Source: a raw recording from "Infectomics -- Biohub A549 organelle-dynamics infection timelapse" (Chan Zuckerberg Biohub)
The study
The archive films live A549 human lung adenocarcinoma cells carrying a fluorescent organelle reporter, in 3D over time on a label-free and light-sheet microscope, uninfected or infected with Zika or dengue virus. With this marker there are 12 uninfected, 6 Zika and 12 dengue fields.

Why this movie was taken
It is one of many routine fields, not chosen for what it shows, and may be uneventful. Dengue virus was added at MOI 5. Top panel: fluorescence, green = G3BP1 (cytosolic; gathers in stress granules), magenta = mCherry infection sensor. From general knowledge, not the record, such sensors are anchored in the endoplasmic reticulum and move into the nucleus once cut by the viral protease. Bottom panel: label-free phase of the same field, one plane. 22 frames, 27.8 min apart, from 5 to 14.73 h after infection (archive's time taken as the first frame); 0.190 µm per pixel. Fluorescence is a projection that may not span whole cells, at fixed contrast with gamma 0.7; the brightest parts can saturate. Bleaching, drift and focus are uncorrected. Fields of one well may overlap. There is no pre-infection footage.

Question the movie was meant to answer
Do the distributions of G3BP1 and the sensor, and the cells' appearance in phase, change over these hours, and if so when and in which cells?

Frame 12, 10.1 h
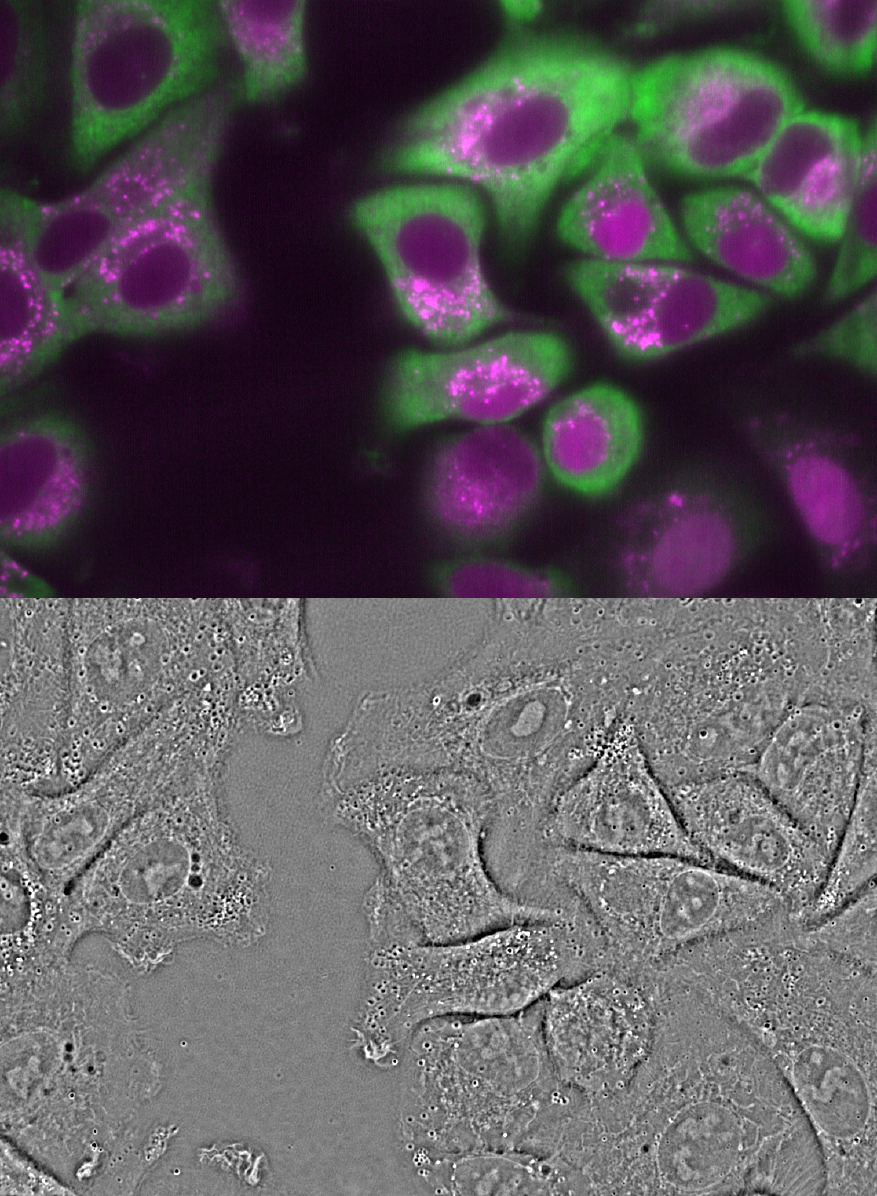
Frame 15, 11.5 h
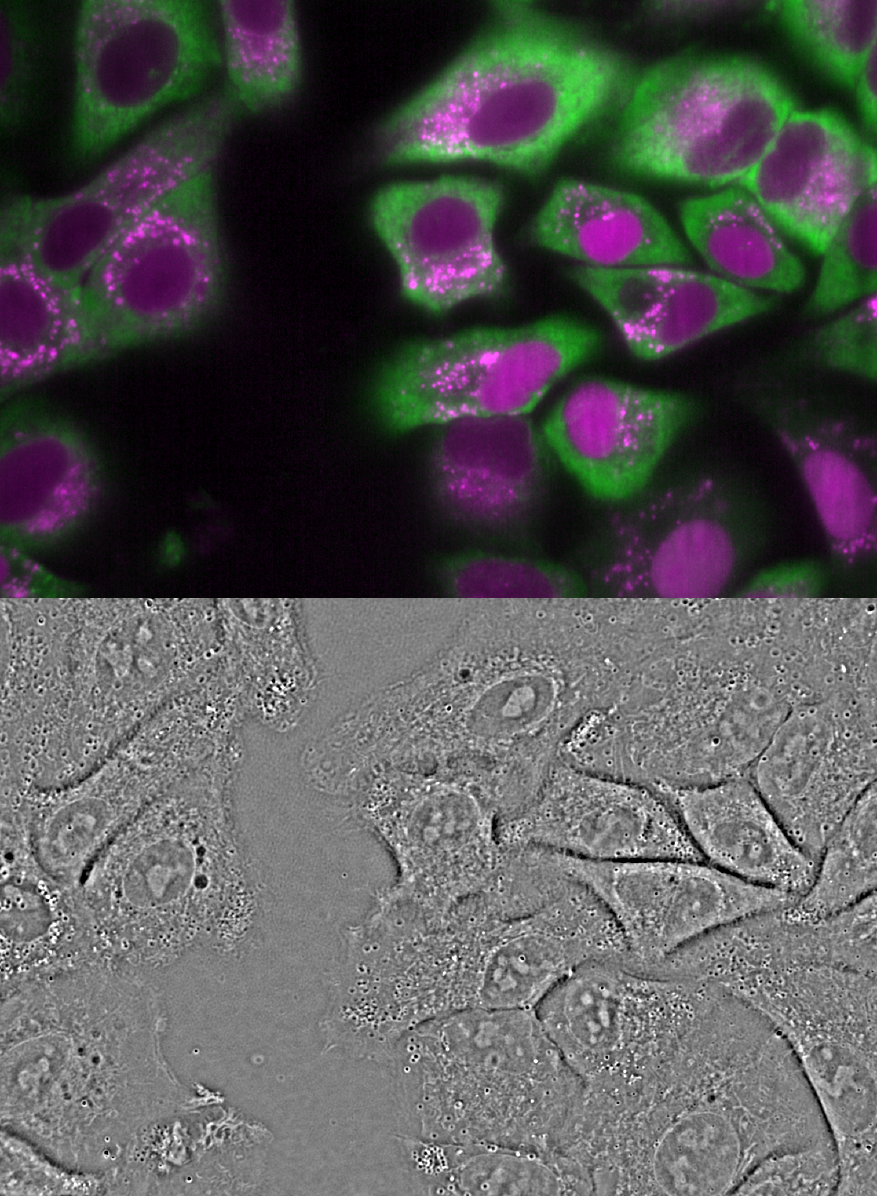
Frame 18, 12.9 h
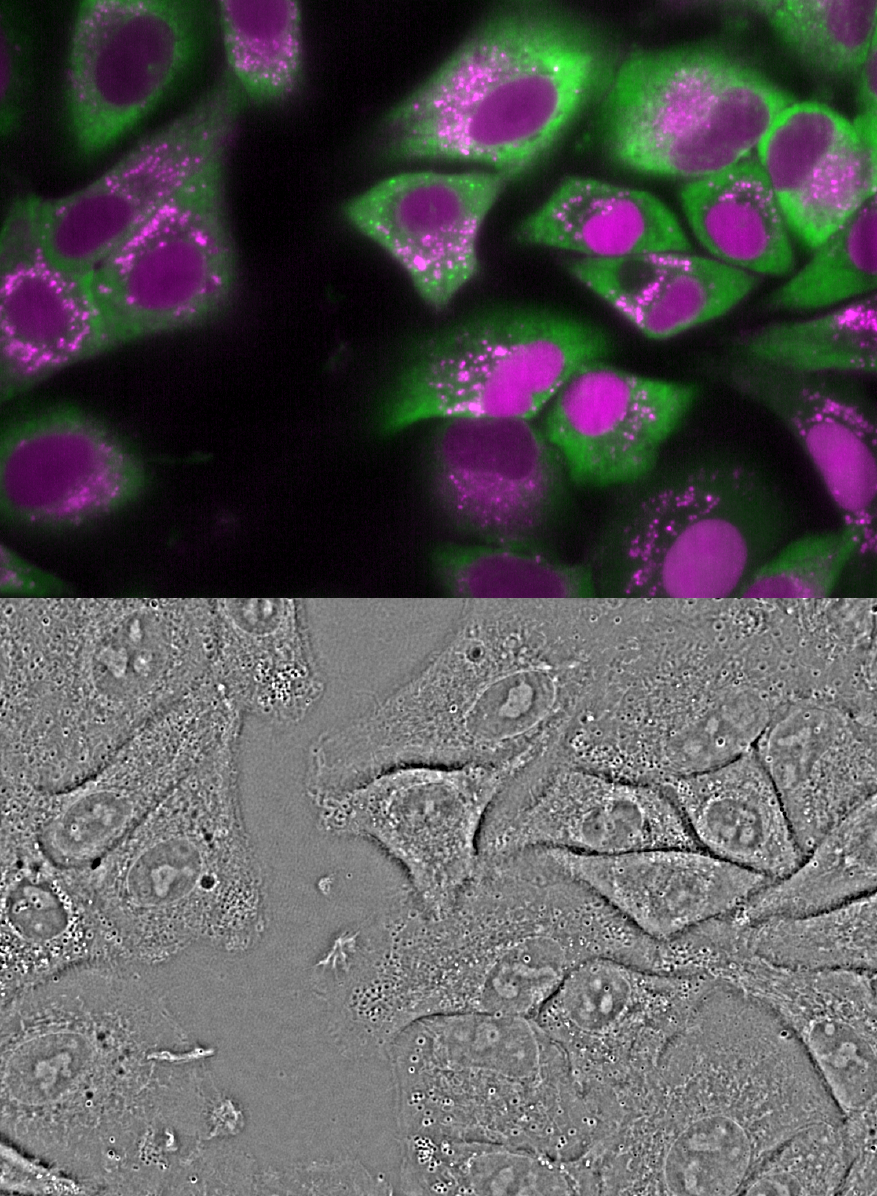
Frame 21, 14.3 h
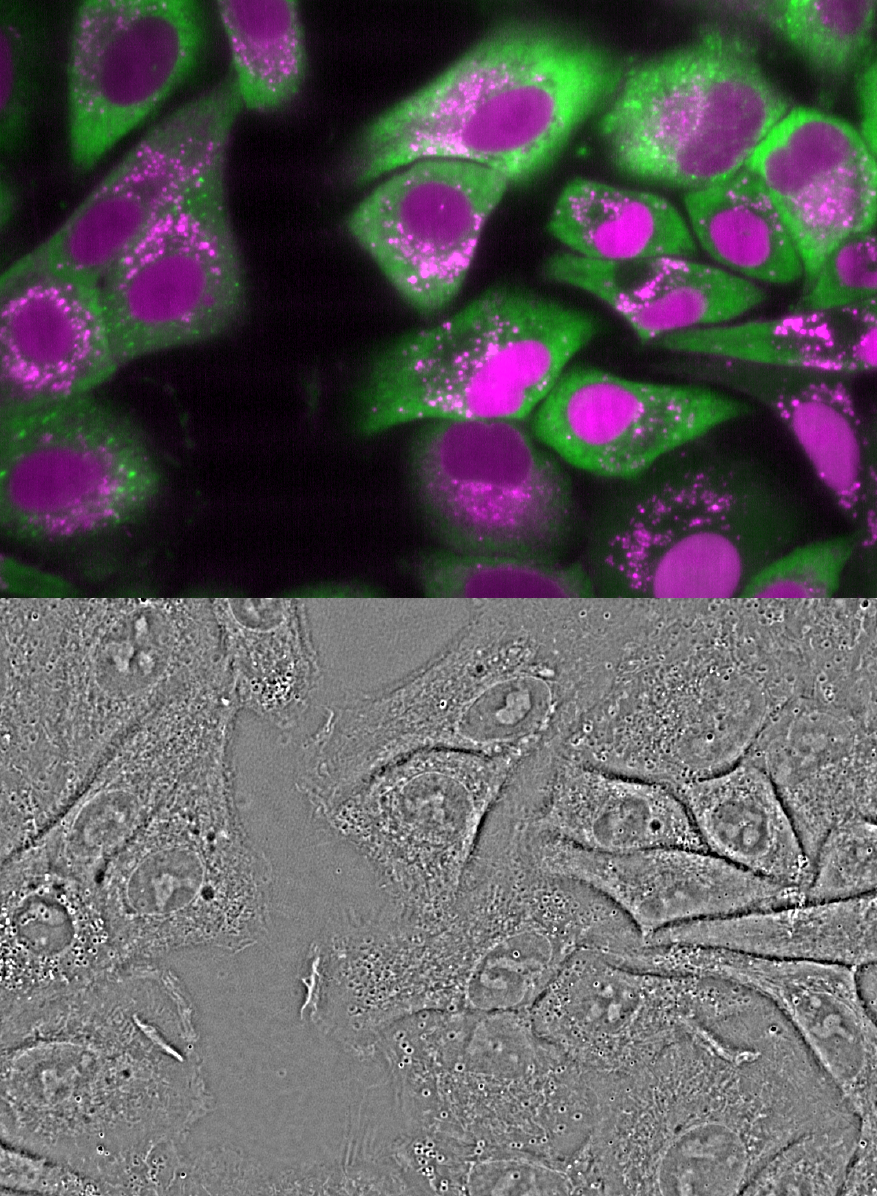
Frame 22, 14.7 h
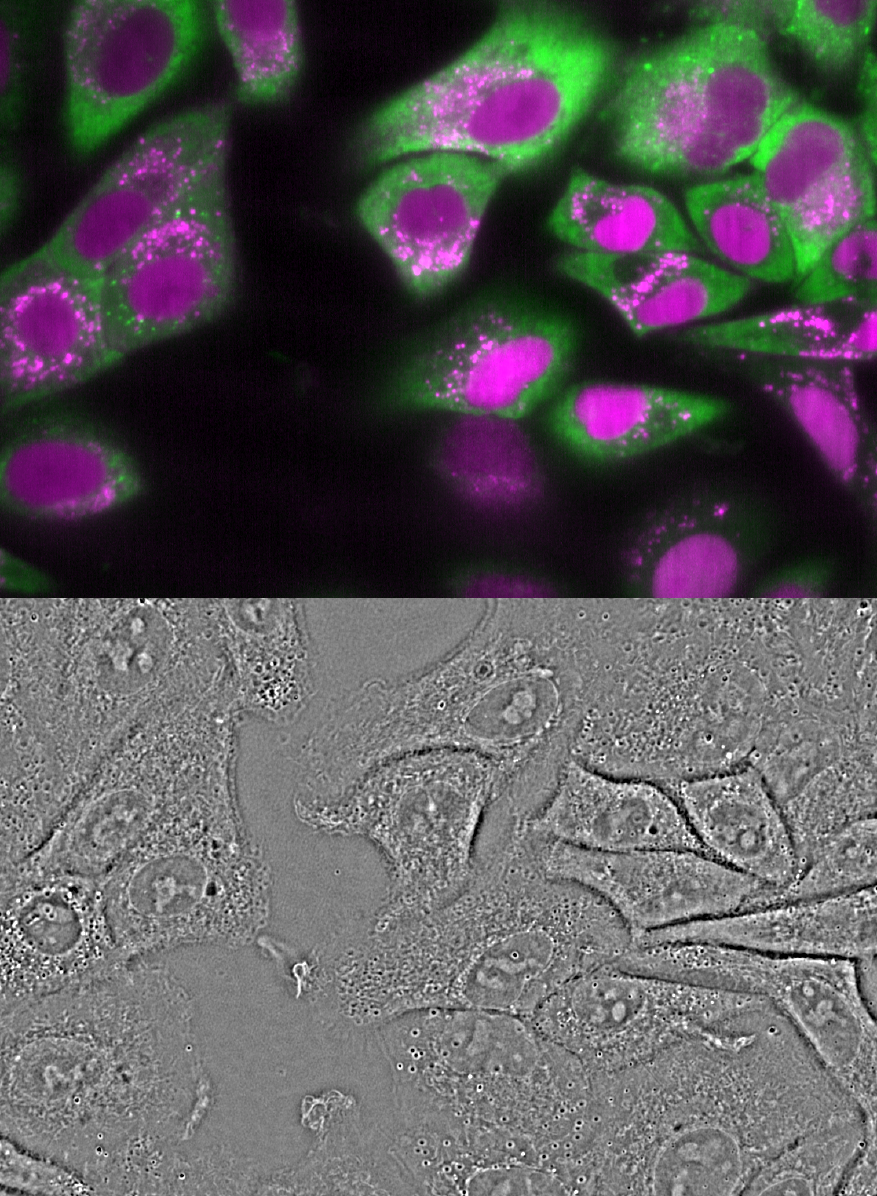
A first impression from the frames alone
G3BP1 condensation and strong nuclear sensor occur in different cells. Seen: all five cells with puncta had low to moderate nuclear mCherry when the puncta formed, and the brightest nuclei sit in cells with smooth G3BP1. Known: dengue often restrains stress-granule assembly, and PKR activated by double-stranded RNA can trigger it. Inference: early sensing may stall translation and hold back protease production, or established infection may suppress condensation. The low-G3BP1 cells carry less weight, because they may have too little G3BP1 to show granules. Five cells could be chance.

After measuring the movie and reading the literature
Granules mostly absent from brightest-sensor dengue cells
In one film of dengue-exposed lung cells, short-lived G3BP1 clumps appeared in five cells with a dim or intermediate infection sensor and not in the brightest ones, but across three fields of the same well the difference (5 of 23 cells against 0 of 14, or 1 of 14 with a faint case) could be chance.

First, what is missing. Mutual exclusion of granules and strong sensor needs independent wells, blind scoring and sensor normalised to its own expression; none was possible or run here. The statistical test came out non-significant for clear bursts.

What is seen is narrower. In this movie five cells form G3BP1 clumps between frames 17 and 22, beside smooth neighbours. The four that could be measured had nuclear mCherry of 70-95 at their peak; the bright division sisters reached 202-231 without a burst. Strong synthetic spots in bright cells were mostly recovered (15-18 of 20), although faint ones could be missed.

These puncta cells are probably infected: their nuclear sensor is above uninfected cells (77 against 40) and rising. That makes them intermediate rather than sensor-negative.

Over three fields of one well, clear bursts occur in 0 of 14 bright and 5 of 23 other tracks (p=0.13). A laxer cut gives 7 of 23 and p=0.031, but that cut lies near the detector's noise. A bright lens-shaped cell shows faint brief puncta by eye; counting it gives p=0.12. There is no graded relation, because the dimmest cells lack puncta too. Uninfected cells gave 0 of 16 in the same window, too few to prove infection-specificity.

The mechanism is untested. Suppression by established infection would fit known biology. The alternative that clumping holds back protease production has no support: the sensor rose 1.34-fold in puncta cells, 1.37 in bright cells and 1.45 in the rest. Bright cells showed no clear burst on passing through the intermediate range, which argues against a compulsory stage, though 28-min sampling could miss one. Some clumping looks unrelated to sensor rise: one cell condensed G3BP1 at 6.4-6.9 h near control sensor level and then blebbed. Stress granules and RNase L-dependent bodies cannot be told apart here.

The display cannot have invented asynchronous, green-only bursts, but a projection that does not span the cell could hide puncta in thick cells and alter nuclear brightness.

The record has no paper. The nearest work I opened, PMC5225315, reports fewer arsenite-induced granules with more viral NS5 per dengue-infected Huh7 cell, and cites sporadically oscillating granules. What remains new is the live, spontaneous A549 version, as an unproven trend. The remaining dengue fields scored blind, faster imaging, an eIF3 stain, and PKR and RNase L knockouts would decide.

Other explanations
(1) Chance with sparse sampling, about 40%: 5 clear events, one well, 28-min interval, cut chosen afterwards. (2) Stress unrelated to sensor, about 10%: a C4_002001 cell had puncta at frames 4-5 at nuclear level 56, near control range, then blebbed at frame 8; one event cell in C4_002000 was a recent mitotic daughter. (3) Puncta hold back protease production (first reader's alternative), about 5%: sensor rose 1.34-fold in event cells, 1.45 in other non-bright, 1.37 in bright (p=0.28, 0.97); small n and a stable cleaved sensor make this weak evidence either way. Cross-cutting: identity as RNase L-dependent bodies, about 25%, since A549 cells make small G3BP1 bodies; no stain decides. Low G3BP1 hiding puncta: restricting to G>=25 leaves p=0.033, 0.066, 0.13 at the three thresholds, so it neither explains nor rescues the trend. Artefact: the visible bursts are cell-specific, asynchronous and not red bleed-through, so not made by gamma, fixed contrast, drift or bleaching. But the projection may not span the cell: out-of-range puncta, or haze in thick cells, could create false absences, and nuclear brightness also depends on thickness, focus and sensor expression.

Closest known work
PMC5225315 (opened by keyword), nearest: dengue-infected Huh7; arsenite-induced stress granules correlated negatively with viral level per cell (nuclear NS5, Fig S4D by text and caption); no spontaneous eIF3B granules in fixed cells; cites the group's earlier 'few sporadically oscillating SGs' in dengue-infected Huh7. Same: per-cell inverse relation and rare transient granules. Left as new: only the live, spontaneous setting in A549 at 5-15 h with a protease sensor, and there the inverse relation is not significant. PMC6613768 (opened): Zika, about 10% of infected Huh7 with TIA-1 granules, arsenite granules suppressed. PMC10653888 (opened): A549, dengue 4, PKR-dependent eIF2alpha phosphorylation after 12 h, peak 24 h; several puncta here come earlier. PMC7008361 (opened): RNase L-dependent G3BP1 bodies in A549 after poly(I:C). PMC8177694 (opened): dengue activates RNase L decay in A549 while viral protein is still made. PMC4996823 (opened): review, oscillating granules in hepatitis C. PMC9640912 (search opening only): live dengue protease reporter. PMC3873964 (Ruggieri 2012) unavailable.

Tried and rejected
First spot detector was swamped by edges and texture and replaced. Graded intensity test: no relation. Obligatory granule stage: not supported. Sensor stall after puncta: not seen. One bright C4_002001 cell had a threshold-level excess of 2.3 at frame 1 while still dim, not confirmed as puncta. NOT RUN: nuclear-to-perinuclear ratio per event (raw nuclear intensity was used, so sensor expression is not normalised), blind scoring, replicate wells, faint-spot recovery, field-overlap check, any stain or knockout.

